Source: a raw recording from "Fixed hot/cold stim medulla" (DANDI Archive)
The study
Live larval zebrafish are imaged by two-photon microscopy while the water flowing past them is warmed and cooled, to ask how medulla neurons represent hot and cold.

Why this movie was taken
It is one of many; optical planes were recorded one after another, each during its own run of the same temperature sequence, and it was not chosen for what it shows. Fish 88, 6 days old, nac -/-; Elavl3-H2B:GCaMP6s, plane index 13, aimed at the medulla (hindbrain); neighbouring regions may be included. One grey panel: each small spot is a neuronal nucleus, brighter when its neuron is active. Clip 0-1068 s, 171 frames, each a 6.3 s average, so fast events are blurred; pixels 0.893 µm. Approximate water temperature (°C): 24.7 until 26 s; 18.6 at 77 s; 25.1 at 102 s; 24.1 at 136 s; 30.8 at 160 s; 28.7 at 195 s; about 34 at 214-224 s; about 32.3 at 250-318 s; about 18.2 at 411-499 s; about 25.2 at 540-625 s; 32.8 at 666 s, then about 32 until 742 s; 25.4 at 807 s; 24.2 at 867 s; about 18 at 921-970 s; about 29.4 at 1005-1020 s; 25.2 at 1050 s; 30.5 at the end. Light smoothing, fixed contrast, no motion or bleaching correction; photon speckle and focal drift possible; the picture may be rotated or mirrored.

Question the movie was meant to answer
Does the fluorescence of nuclei in this plane change with water temperature, and if so where and when?

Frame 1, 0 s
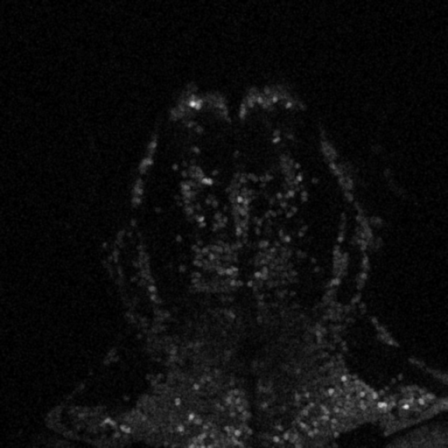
This is the brain of a live 6-day-old larval zebrafish, in a plane aimed at the medulla, where sensory input is turned into commands for swimming and posture. In other work on larvae, trigeminal sensory neurons detect water temperature through their endings in the skin and project to the hindbrain, where some neurons follow the temperature itself and others its rate of change. The experiment asks which neurons here respond to warming, cooling or both, and whether they respond briefly or throughout.

H2B holds GCaMP6s in the nucleus, so each spot is one neuron. Firing raises calcium, which spreads into the nucleus and brightens the sensor. Nuclear calcium clears over seconds, so responses should outlast the firing.

The neurons form roughly mirror-image groups on either side of a midline, with thin lateral strips and a dense, broader population at one end. Dark spaces between groups are probably neuropil and fibre tracts, which contain few nuclei. Orientation is uncertain, so I cannot name these regions confidently.

The water is near 24.7 °C, before the first cooling. Most nuclei are dim; scattered ones are bright, especially in the broad end. These may be spontaneously active or simply express more sensor; one frame cannot say which. This is the baseline.

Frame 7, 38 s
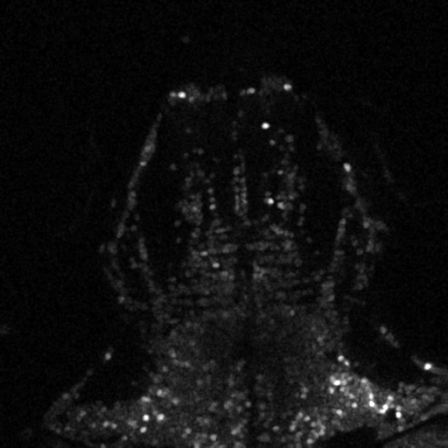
Neurons at both lateral edges of the broad population become active soon after cooling begins. On the brighter side their nuclei start to brighten at 31 s and form a conspicuous cluster by 38 s; on the opposite side fewer nuclei stand out. This timing fits a cold-driven response, beginning well before the water reaches its minimum, so falling temperature may itself be the signal. One onset cannot separate that from spontaneous activity or a movement-related response. The side difference lies mostly in the baseline: the opposite edge starts about half as bright, and both edges gain about 40% by 38 s. A tilted plane or uneven sampling could produce that, so it is not evidence of one-sided drive.

Most neurons elsewhere show no comparable change, so this is not a general effect of cold on the sensor. The bright nuclei farther from the broad end were already bright by 19-25 s, before cooling.

The tissue settled to a different depth over the first 19 s, exposing transverse rows of nuclei probably separated by crossing fibres. The 19-25 s frames are therefore a better baseline than 0 s.

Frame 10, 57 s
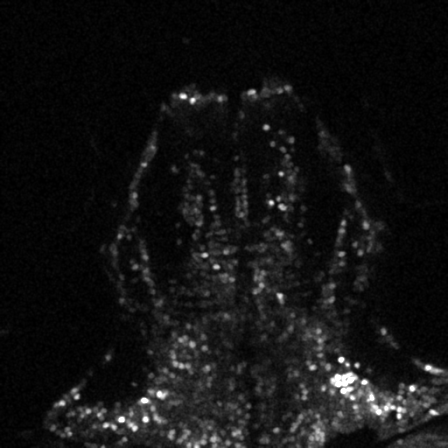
Cold-associated activity builds at the lateral edges and, by 57 s, has begun to spread through most of the plane. In a compact group at the brighter edge, nuclei brighten step by step from 38 to 57 s until they are among the brightest in view, and the nuclei just lateral to them keep gaining more slowly. This would suit neurons that follow or integrate the growing cold. Because nuclear calcium clears slowly, the rise may also be accumulation of sensor signal from steady firing.

The opposite edge gains at least as much in proportion, reaching about 2.5 times its baseline. From about 50-57 s, with the water near 21-22 °C, the transverse rows, the medial population and the lateral strips also brighten, by roughly half at 57 s. The rows keep nearly the same pattern from 38 to 57 s, so a change of depth explains little of this. A wave of later-recruited neurons is the likelier reading, with colder thresholds, slower integration or a general rise in arousal or movement as possible causes; the cold water acting on the sensor itself is not yet excluded.

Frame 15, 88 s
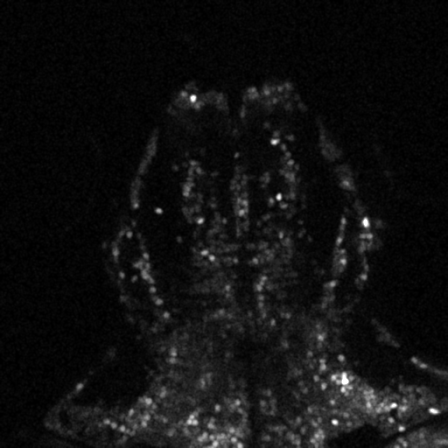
Cold-driven activity becomes nearly plane-wide, peaks at 63-75 s near the coldest point, then falls as the water rewarms. The compact group stays at the top of the brightness range from 57 to 82 s, so these neurons probably keep firing, or keep their calcium high, throughout the cooling. The edges reach about 2.5-3 times baseline, and the lateral strips, transverse rows, inner columns and medial population about 1.7-2.2 times. Cold therefore recruits a large share of the neurons in this plane, not only the edges.

The broad edges fall from 82 s and are near 1.4 times baseline by 88 s, with the water about midway back to 25 °C. The compact group lags slightly, as slow nuclear calcium clearance would predict. The rows change only gradually through this fall, so most of it is probably real. It suits neurons that shut off when cooling stops or reverses.

Not every cell follows that course. One nucleus in the lateral strip on the brighter side stays bright to 88 s, and an isolated nucleus near the opposite strip brightens only from 82 s, peaking at 88 s. These cells may respond late, or at the end of cooling.

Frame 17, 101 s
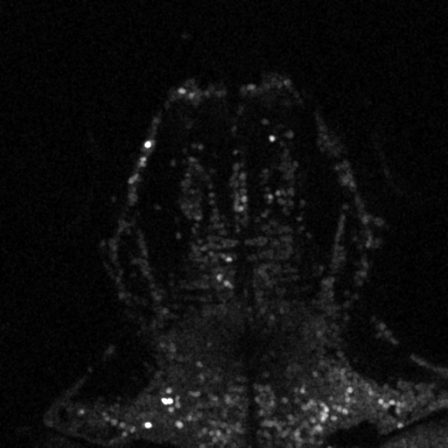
Cold-associated activity is nearly gone as the water returns to about 25 °C. The few nuclei still bright at the brighter lateral edge at 88 s dim sharply by 94 s and do not recover by 101 s, and the isolated nucleus near the opposite strip fades too. The lateral-strip nucleus that outlasted the cold also dims, so it now looks like a late decay rather than an exception. All fit firing that stops on rewarming, followed by calcium clearance.

Other neurons become bright during the rewarming. On the opposite side, a lateral-strip nucleus lights up by 94 s and strengthens by 101 s. A close pair in the opposite broad population begins to brighten at 94 s and is very bright at 101 s, together with a nucleus just beside it and a single one nearer the broad end; three nuclei beside the midline stand out at 101 s. They could signal warming or the end of cold, or be active with a movement.

However, the fibre-separated rows shift pattern and the tissue moves, so the plane has changed depth. Some losses and gains may therefore be different cells in focus; a repeat at the next rewarming would be stronger evidence.

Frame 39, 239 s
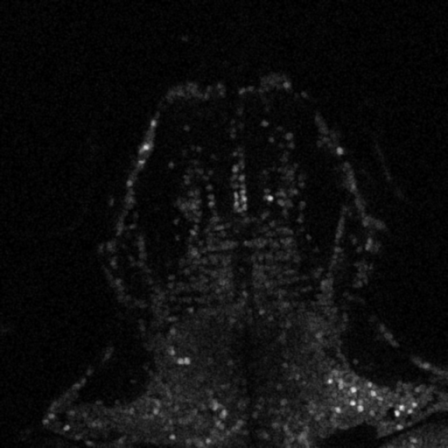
Hindbrain neurons fire briefly on each fast warming step. As the water first climbs to 31 °C, a tight group beside the midline on the brighter side lights up at 157 s and is strongly active at 163 s, with the medial broad population; by 170 s most of it has dimmed. The same nuclei fire again at 214 s, on the climb to about 34 °C, together with both lateral edges. By 220 s, at similar depth and with the water still at its hottest, most have fallen back, with a weak remnant at 226 s and none by 239 s. Two bursts in the same cells, both ending while the water is hot, favour coding of rising temperature, or a burst of swimming, over sustained heat.

The pair seen at 101 s fades by about 126 s at steady 25 °C and does not return during these heat steps, so it does not signal warming in general; rewarming from cold remains possible. Some nuclei at the brighter edge are bright near 25 °C and throughout the heating, so activity there is not specific to cold.

The midline group is mostly one-sided. In other larvae, hindbrain activity separates left from right during turning [PMC3674334], so a link to turns is possible, but here it is a guess.

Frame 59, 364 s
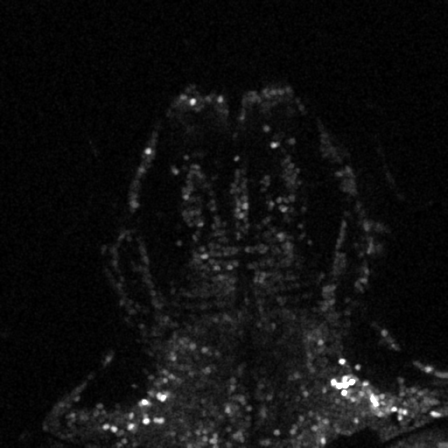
Cooling again recruits the lateral edges of the broad population, which makes spontaneous activity a much weaker explanation for the first response. Through the warm plateau the edges are quiet, close to their level at 25 °C, with a modest waning of some nuclei by 302-320 s although the water stays near 32 °C.

The opposite edge starts to brighten at 320-327 s, as cooling begins. The compact group on the brighter side follows from about 339 s, has roughly doubled by 346 s, and is near the top of the brightness range at 364 s. By 346 s both edges are about 30-35% above baseline. The water is then near 28-29 °C, well above its 18 °C minimum, so these neurons respond to falling temperature without needing deep cold; movement triggered by cooling remains possible.

Depth looks similar from 239 to 346 s, so the onset is reliable. The plane shifts around 364 s, but the compact group was already strong at 358 s, before most of that shift. Nuclei that were bright in the heat lie beside the compact group rather than within it, so this edge probably mixes differently tuned neurons.

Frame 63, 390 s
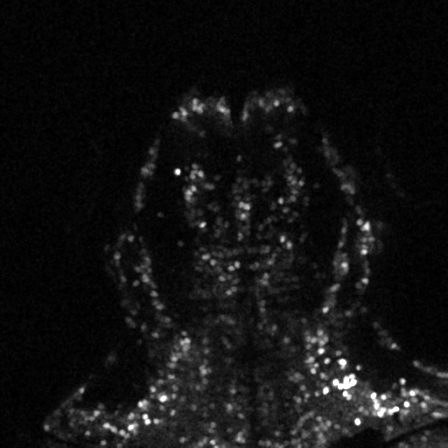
The compact lateral group keeps its calcium high as the water cools toward 18 °C, while more neurons join around it and then across the plane. Its nuclei keep the same arrangement and stay near the top of the brightness range from 364 to 390 s, as at 57-75 s in the first cooling. This repeat supports sustained firing through cooling, although slow nuclear calcium would smooth over bursts, and clipping hides any further rise.

Medial to this group and toward the narrower end, a column of nuclei brightens stepwise from 371 s, near 24 °C, and a fainter counterpart appears on the opposite side. These may be neurons with colder thresholds or slower integration. On that opposite side, an isolated nucleus near the inner columns rises steadily from dim to very bright by 383-390 s, which could be cold-related or spontaneous.

By 390 s the lateral strips, far end and inner columns are brightening too, near the 22 °C at which a plane-wide rise began in the first cooling. The plane has drifted in depth since 364 s, which could favour some cells. It does not explain the gain, because the same depth at 0 s, before any cooling, showed these regions far dimmer.

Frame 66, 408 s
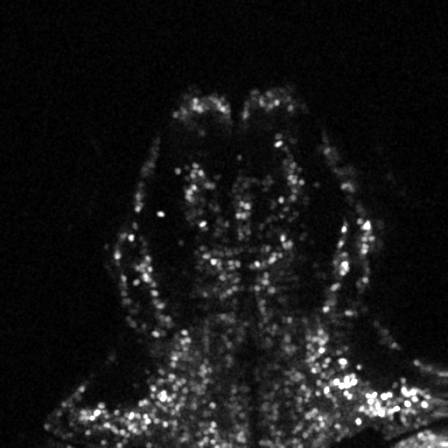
Deep cold now drives neurons across almost the whole plane. From 390 to 408 s, as the water falls from about 22 to 19 °C, the lateral strips rise from about twice to more than three times their early level, and the transverse rows, inner columns and medial population reach nearly twice theirs. The compact group holds its arrangement and near-maximal brightness, consistent with sustained firing, though clipping could hide a modest change. Lateral to it, more nuclei brighten from 402 s, and by 408 s many stand out along the opposite edge.

The rows keep their pattern over these frames, so a depth shift does not account for the spread. A similar wave began near 21-22 °C in the first cooling, which suggests that absolute cold helps to recruit these neurons, beyond the fall itself; slower integration or movement remain possible.

The isolated nucleus that rose before 390 s dims by 408 s, arguing against sustained cold coding in that cell. A second isolated nucleus nearer the lateral strip brightens from 396 s as the first fades. It lies where a nucleus lit up late in the first cooling, at 82-94 s, so it may be cold-timed rather than spontaneous.

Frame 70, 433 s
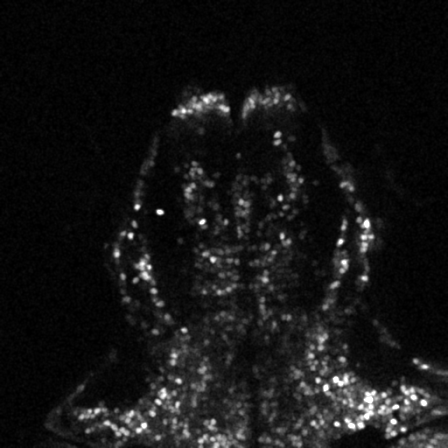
The compact cold-associated group starts to lose calcium now that the water has stopped cooling and sits near 18 °C. Its nuclei keep their arrangement, but the nearly fused bright cluster at 408 s thins between 421 and 433 s into separate, less intense nuclei, and the column medial to it fades from its 415 s peak. The farther-lateral neurons and the opposite edge decline too. This suits neurons driven mainly by falling temperature, or adapting to steady cold.

The transverse rows hold the same pattern from 408 to 433 s, so the plane has stayed at nearly the same depth and the decline is real. The medial population and the rows themselves start to fade as well, so the plane-wide wave has passed its peak.

Neurons differ in how fast they adapt. Nuclei just toward the broad end from the compact group are still gaining to about 427-433 s, and the far end keeps brightening, to about three and a half times its early level at 433 s. The lateral strips fall only slightly. Late or slowly adapting cold drive would explain this.

The isolated nucleus near the lateral strip is still bright at 433 s, so repeated or prolonged firing is likelier than a single brief burst.

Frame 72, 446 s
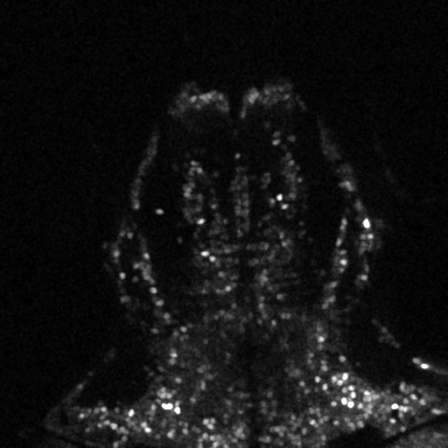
Cold-associated activity keeps falling while the water stays near 18 °C, as expected of neurons that adapt to steady cold or respond mainly to cooling. From 440 to 446 s the brighter edge thins to scattered bright nuclei, and the farther-lateral neurons fade with it. The far end, both lateral strips and the broad population dim together, so the adaptation is plane-wide. The far end loses most of its late gain within about 13 s, so that response is transient too.

The plane drifts gradually over these frames, and a few cells may have left focus, but brightness averaged over whole regions falls as well, which a small shift would hardly produce.

Against this dimming, a tight trio in the opposite broad population brightens stepwise, as do two nuclei in the inner column on the brighter side. The trio includes a close pair in the place where a pair lit up during the first rewarming, so it may be the same neurons, now active late in the cold; movement, spontaneous firing or entry into focus remain possible. The isolated nucleus near the lateral strip holds to 440 s, then dims, consistent with a prolonged bout ending.

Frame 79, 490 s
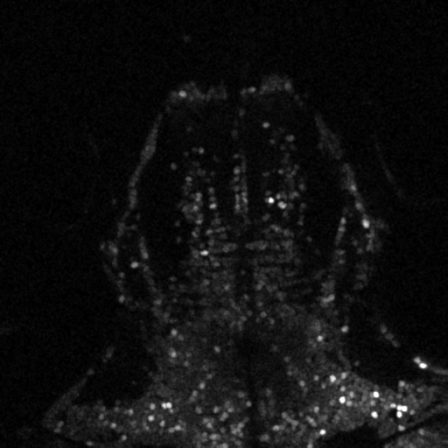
Cold-driven neurons continue to lose calcium although the water stays near 18 °C, strong support for adaptation to steady cold or a drive that depends on cooling. The compact group falls steadily from 446 s and is near its pre-cooling level by 490 s, when the rows, columns and medial population have also nearly returned. The transverse rows keep almost the same pattern from 459 to 490 s, so this decline is real. By 490 s the depth is close to that of the 19-25 s baseline; similar brightness at 18 and 25 °C shows that cold water alone does not brighten the sensor.

The fall is not smooth everywhere. At 452-459 s nuclei beside and lateral to the compact group and cells beside the midline regain some brightness before fading, as a brief burst or movement would produce.

On the opposite edge the bright trio reduces to a close pair, which stays very bright to 484 s and only begins to dim at 490 s, so these neurons outlast the general adaptation. A row nucleus and one in the lateral strip also stay bright; they may be tonically active or rich in sensor. The isolated nucleus near the lateral strip fades out by about 459 s.

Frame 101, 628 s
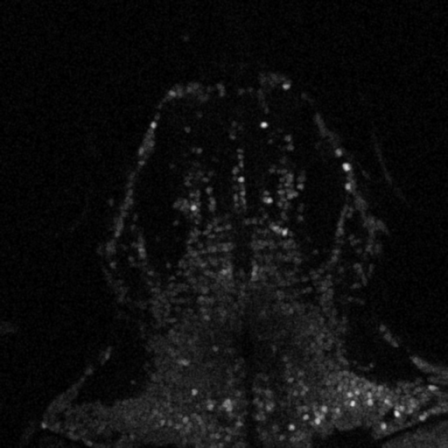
Rewarming brings back a particular set of neurons. The pair on the opposite side fades by 503 s, then lights up from 515 s and is very bright at 521-547 s. At 521-528 s it is joined by the nucleus just beside it, one medial to it and a single cell nearer the broad end, in the arrangement seen at 101-107 s in the first rewarming. All dim by 559 s at steady 25 °C. The repeat makes chance or refocusing less likely, and suggests neurons that signal rewarming from cold or its offset.

Several nuclei at the brighter edge, on the broad-end side of the compact group, also brighten at 521-528 s and then subside; the compact group itself stays quiet. Cells beside the midline on both sides, where the transverse rows meet the broad population, are bright from 534 to 559 s and fade slowly. Depth changed between 490 and 534 s, so some of these may have come into focus.

At 591 s both edges, the rows and the midline cells brighten together for about one frame, at steady depth and temperature. Such bursts therefore occur without a thermal trigger, perhaps with swimming. Some lateral-strip nuclei are bright through much of the plateau.

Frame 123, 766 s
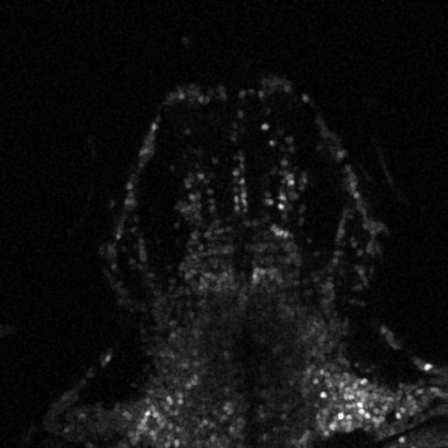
Rapid warming recruits hindbrain neurons briefly, and they quieten during sustained heat. The midline group on the brighter side lights up at 647 s; by 653 s it is joined by many neurons at both lateral edges and in the medial population. These are the same midline nuclei that fired at 163 and 214 s. The edges weaken within a frame or two, while the midline group stays active to about 666 s; by 672-678 s, at similar depth and near the hottest water, only a few of its nuclei remain, and by 722-741 s both regions are quiet near 32 °C. This supports coding of temperature change or a burst of swimming, rather than heat itself.

Once cooling begins, two things overlap. The edges creep up from about 748 s and the compact group gains slowly, as expected of cold drive. At 766 s many other nuclei at both edges, and cells at the row junction beside the midline, flash together with the rows and inner columns. The depth matches that at 741 s, so the flash is real, but it resembles the burst at 591 s in steady water. It could be swimming or startle and is weak evidence for cold tuning.

Lateral-strip nuclei bright at 628 s are dim at similar depth by 722 s, so they are not tonically active.

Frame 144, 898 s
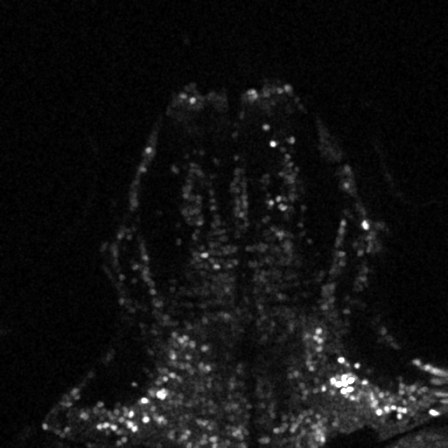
The compact cold-associated neurons signal a recent fall in temperature rather than a fixed one. They strengthen steadily from 773 s and are very bright at 804-810 s, as the water cools from 32 to about 25 °C, then fade by 829 s and are quiet by 842-854 s, with the water steady near 24-25 °C. When cooling resumes at 867 s they brighten within one or two frames and saturate by 898 s. The transverse rows stay similar from 792 to 880 s, so this on-off-on sequence is secure, and the fade probably combines adaptation with slow calcium clearance.

The second step recruits more neurons: by 898 s a column medial to the group, toward the narrower end, is active, as are many cells on the opposite side, whose proportional gain is at least as large. The lateral strips and medial population begin to rise at the same time, near 21 °C. The column and strips also appeared in the earlier deep coolings, so absolute cold probably adds to the drive.

The midline row-junction cells that flashed at 766 s are back to baseline by 779 s, while the rows keep a similar pattern, so that activity was a brief burst and not a sustained response to cooling.

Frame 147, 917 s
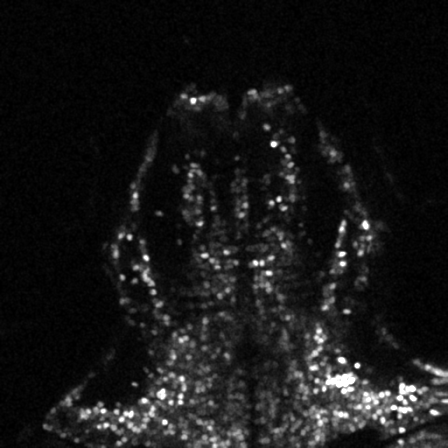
As the water approaches 18 °C, the cold-driven neurons keep their calcium high and the activity spreads across the plane. The compact group holds its arrangement and stays saturated from 898 to 917 s, so sustained firing is likely, but any further rise is hidden. Farther lateral on the same side, a cluster brightens stepwise from 905 s and is among the brightest by 917 s.

The wider gain is large. From 898 to 917 s the lateral strips go from about one and a half to three times their early level, the rows, columns and medial population reach about twice theirs, and the opposite edge more than triples. The row pattern drifts only slightly, and it resembles that at 75 s, so depth cannot explain a doubling. This is the third plane-wide wave; each began as the water passed about 21-22 °C, as expected if many neurons need colder water than the compact group. A general arousal or swimming response to deep cold would look similar.

The tissue also shifts position a little with each cooling, so single cells near the edge of focus are still uncertain. The row nuclei that appear beside the midline at 911-917 s could be part of the wave or a shorter burst.

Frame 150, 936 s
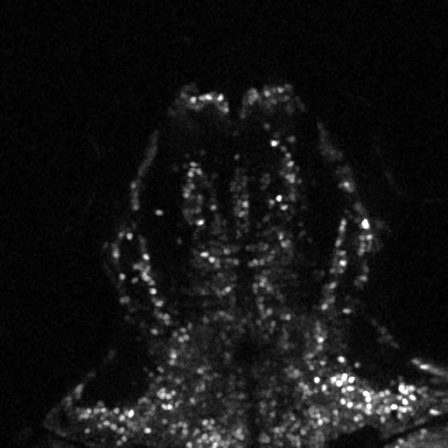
The compact cold-driven neurons begin to lose calcium as the water stops cooling and settles near 18 °C. Their nuclei form an almost fused, saturated cluster at 917 s, which thins stepwise into separate bright nuclei by 930-936 s, and the column medial to them fades in parallel to about half. The same decline followed the earlier deep cooling at a similar delay, so it supports adaptation to steady cold or a drive from falling temperature.

The decline is plane-wide: both edges, the rows, the medial population and, more slowly, the lateral strips all fall, while the rows keep the same pattern. Depth is therefore not a serious rival here. The farther-lateral cluster stays bright but is also falling, and nuclei toward the broad end from the compact group hold their level to 936 s, so neurons differ in how fast they adapt. The far end gains slightly, again as in the earlier cold hold.

On the opposite side, the isolated nucleus near the lateral strip brightens from 917 s and peaks at 930 s, the third time a cell there has lit up around the end of a cooling. The row nuclei beside the midline fade by 936 s, so they show no sustained cold response here.

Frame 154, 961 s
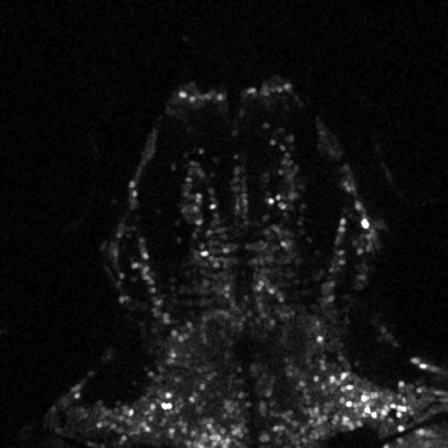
The cold-driven neurons lose more calcium while the water stays near 18 °C, repeating the decline of the earlier cold hold and supporting adaptation or a drive from falling temperature. The compact group and the farther-lateral cluster both dim by 942 s and again by 949 s, along with the lateral strips and rows. The row pattern holds throughout, so both steps are real. Scattered nuclei at that edge remain bright to 961 s, so the adaptation is incomplete or varies between cells.

At 955 s the decline is interrupted: the rows, midline cells and both edges brighten together, the rows from about 1.3 to 1.6 times their early level, and fall again by 961 s. The compact group does not join in. In steady water at steady depth this is probably a movement-related or spontaneous burst, and one occurred at a similar stage of the earlier hold.

On the opposite side, the isolated nucleus near the lateral strip fades out between 936 and 955 s, as one in that position did at the same stage of the earlier hold, so thermally timed activity is likelier than a spontaneous bout. A close pair in the opposite broad population stays very bright, as in the earlier hold; late cold drive is possible.

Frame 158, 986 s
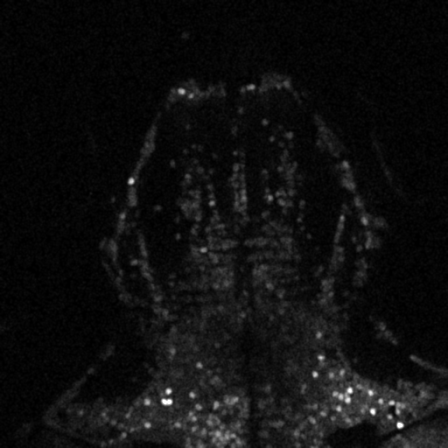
Most cold-driven neurons lose their remaining calcium as the cold hold ends and the water begins to rewarm. The compact group and many nuclei at both edges fade stepwise from 961 to 980 s, starting near 18 °C, consistent with adaptation followed by less cold drive. The transverse rows keep their pattern to 980 s, so the loss is largely real; by then the rows and columns are within about 10% of their early level although the water is still below 20 °C.

At 986 s, with the water near 22 °C, a few neurons brighten against this dimming. The close pair in the opposite broad population, weaker at 980 s, becomes very bright again, with the nucleus beside it and one medial to it, in the arrangement seen in both earlier rewarmings (101-107 and 521-528 s). A nucleus in the opposite lateral strip also brightens, as one there did during the first rewarming. Three repeats make these cells good candidates for signalling rewarming from cold. The pair was also bright late in the cold, so it may carry both late cold drive and the offset, or neighbouring cells may replace one another as the tissue moves. Two nuclei at the brighter edge toward the narrower end and several within it also stand out.

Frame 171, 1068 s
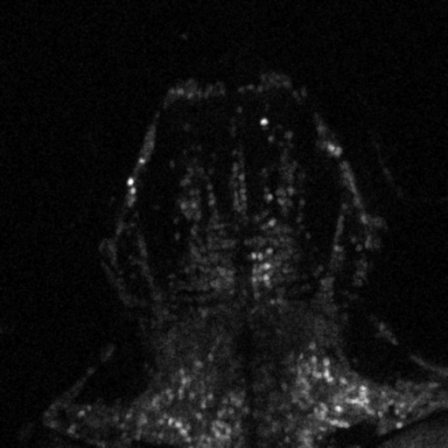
Warming again recruits neurons in sequence. At 993 s, near 24 °C, the rewarming set on the opposite side is at its brightest, with its single cell nearer the broad end; by 999 s it is dimming and by 1005 s mostly gone, so it does not code sustained warmth. At 999 s, near 27 °C, row nuclei beside the midline brighten on both sides with much of the brighter lateral edge, and by 1011 s they are nearly quiet in 29 °C water. On the final climb, at 1068 s, the midline nuclei active at 163, 214 and 653 s fire again, mostly on one side, and both edges and the medial population brighten. This repetition favours coding of rising temperature, or swimming evoked by it, over steady heat.

Between these climbs the water cools by about 4 °C in 30 s, as fast as in the earlier coolings, yet the compact cold group stays near baseline. The rows at 1049-1055 s match those at 760 s, so the group should be in focus, and at the start of the two slower falls from 32 °C it had responded to drops of similar size. Rate of cooling alone therefore does not predict its firing; duration, starting temperature or recent adaptation to cold must also matter.

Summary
In other work, trigeminal neurons carry skin temperature to the hindbrain; this movie shows its neurons responding to temperature changes more than to steady temperatures. Cooling acts in two stages. A compact group at one lateral edge of the broad population, and neurons at the opposite edge, become active early: from 31 s, from about 320-346 s near 28-31 °C, and gradually from about 766 s. Then, each time the water passes about 21-22 °C, much of the plane joins: the lateral strips, transverse rows, inner columns and medial population rise to about two to three times their early level, peaking at 63-75, 408-421 and 917 s. Both stages fade on rewarming or within a minute or so of steady cold, probably through adaptation plus slow nuclear calcium clearance. The compact group also fades when cooling pauses near 25 °C (829-854 s). Rapid warming briefly recruits one midline group with both edges at 163, 214, 653 and 1068 s. A small set of cells on the opposite side lights up at each rewarming from cold (101-107, 521-528 and 986-993 s).

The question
Yes. Cold-evoked brightening is repeatable and covers most of the plane; only its early stage is confined to the lateral edges. Depth drift does not explain it: the 0 s frame lies at nearly the depth of the deepest cold yet is far dimmer, and neighbouring planes of this fish and a plane of another fish brighten at the same times. A passive effect of cold on the sensor is also unlikely, because by 490 s most regions are back near baseline at 18 °C. The cold response is not clearly one-sided: one edge is about twice as bright throughout, but both rise by similar proportions. Heat-related activity is smaller and brief. The movie cannot separate temperature coding from swimming, and bursts at 591 and 955 s, in steady water, show that activity also occurs without a thermal step. Depth changes still make the fate of some single cells uncertain, and clipping hides the peak of the brightest nuclei.

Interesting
1. Cold recruits neurons in order: the compact group early in a fall from 32 °C, a medial column below about 24 °C, and much of the plane near 21-22 °C. Yet all adapt to steady cold, and the compact group ignores the fast 4 °C drop at 1020-1050 s, at a depth where it should be visible. Neither rate nor absolute temperature alone fits; duration, starting point or recent adaptation must matter. Confidence is high for the order, moderate for the cause. Cooling steps of equal rate and size from different starting temperatures, with rests, would test it.

2. The same midline nuclei fire on four warming climbs, mostly on one side, and quieten within about 6-30 s while the water is still hot; at 999 s a related set fires on both sides. They could encode warming rate or drive swims and turns. I am sure of the activity, unsure of its meaning. Tail tracking, then warming under paralysis with fictive motor recording, would separate these.

3. A close pair and its neighbours fire in the same arrangement in all three rewarmings from 18 °C, but not on warming from 25 °C. They may signal the end of cold. The pair is also bright late in both long cold holds, so it may not be a pure offset cell. Confidence is moderate. Holding cold for different times before rewarming, in a motion-corrected volume, would decide.

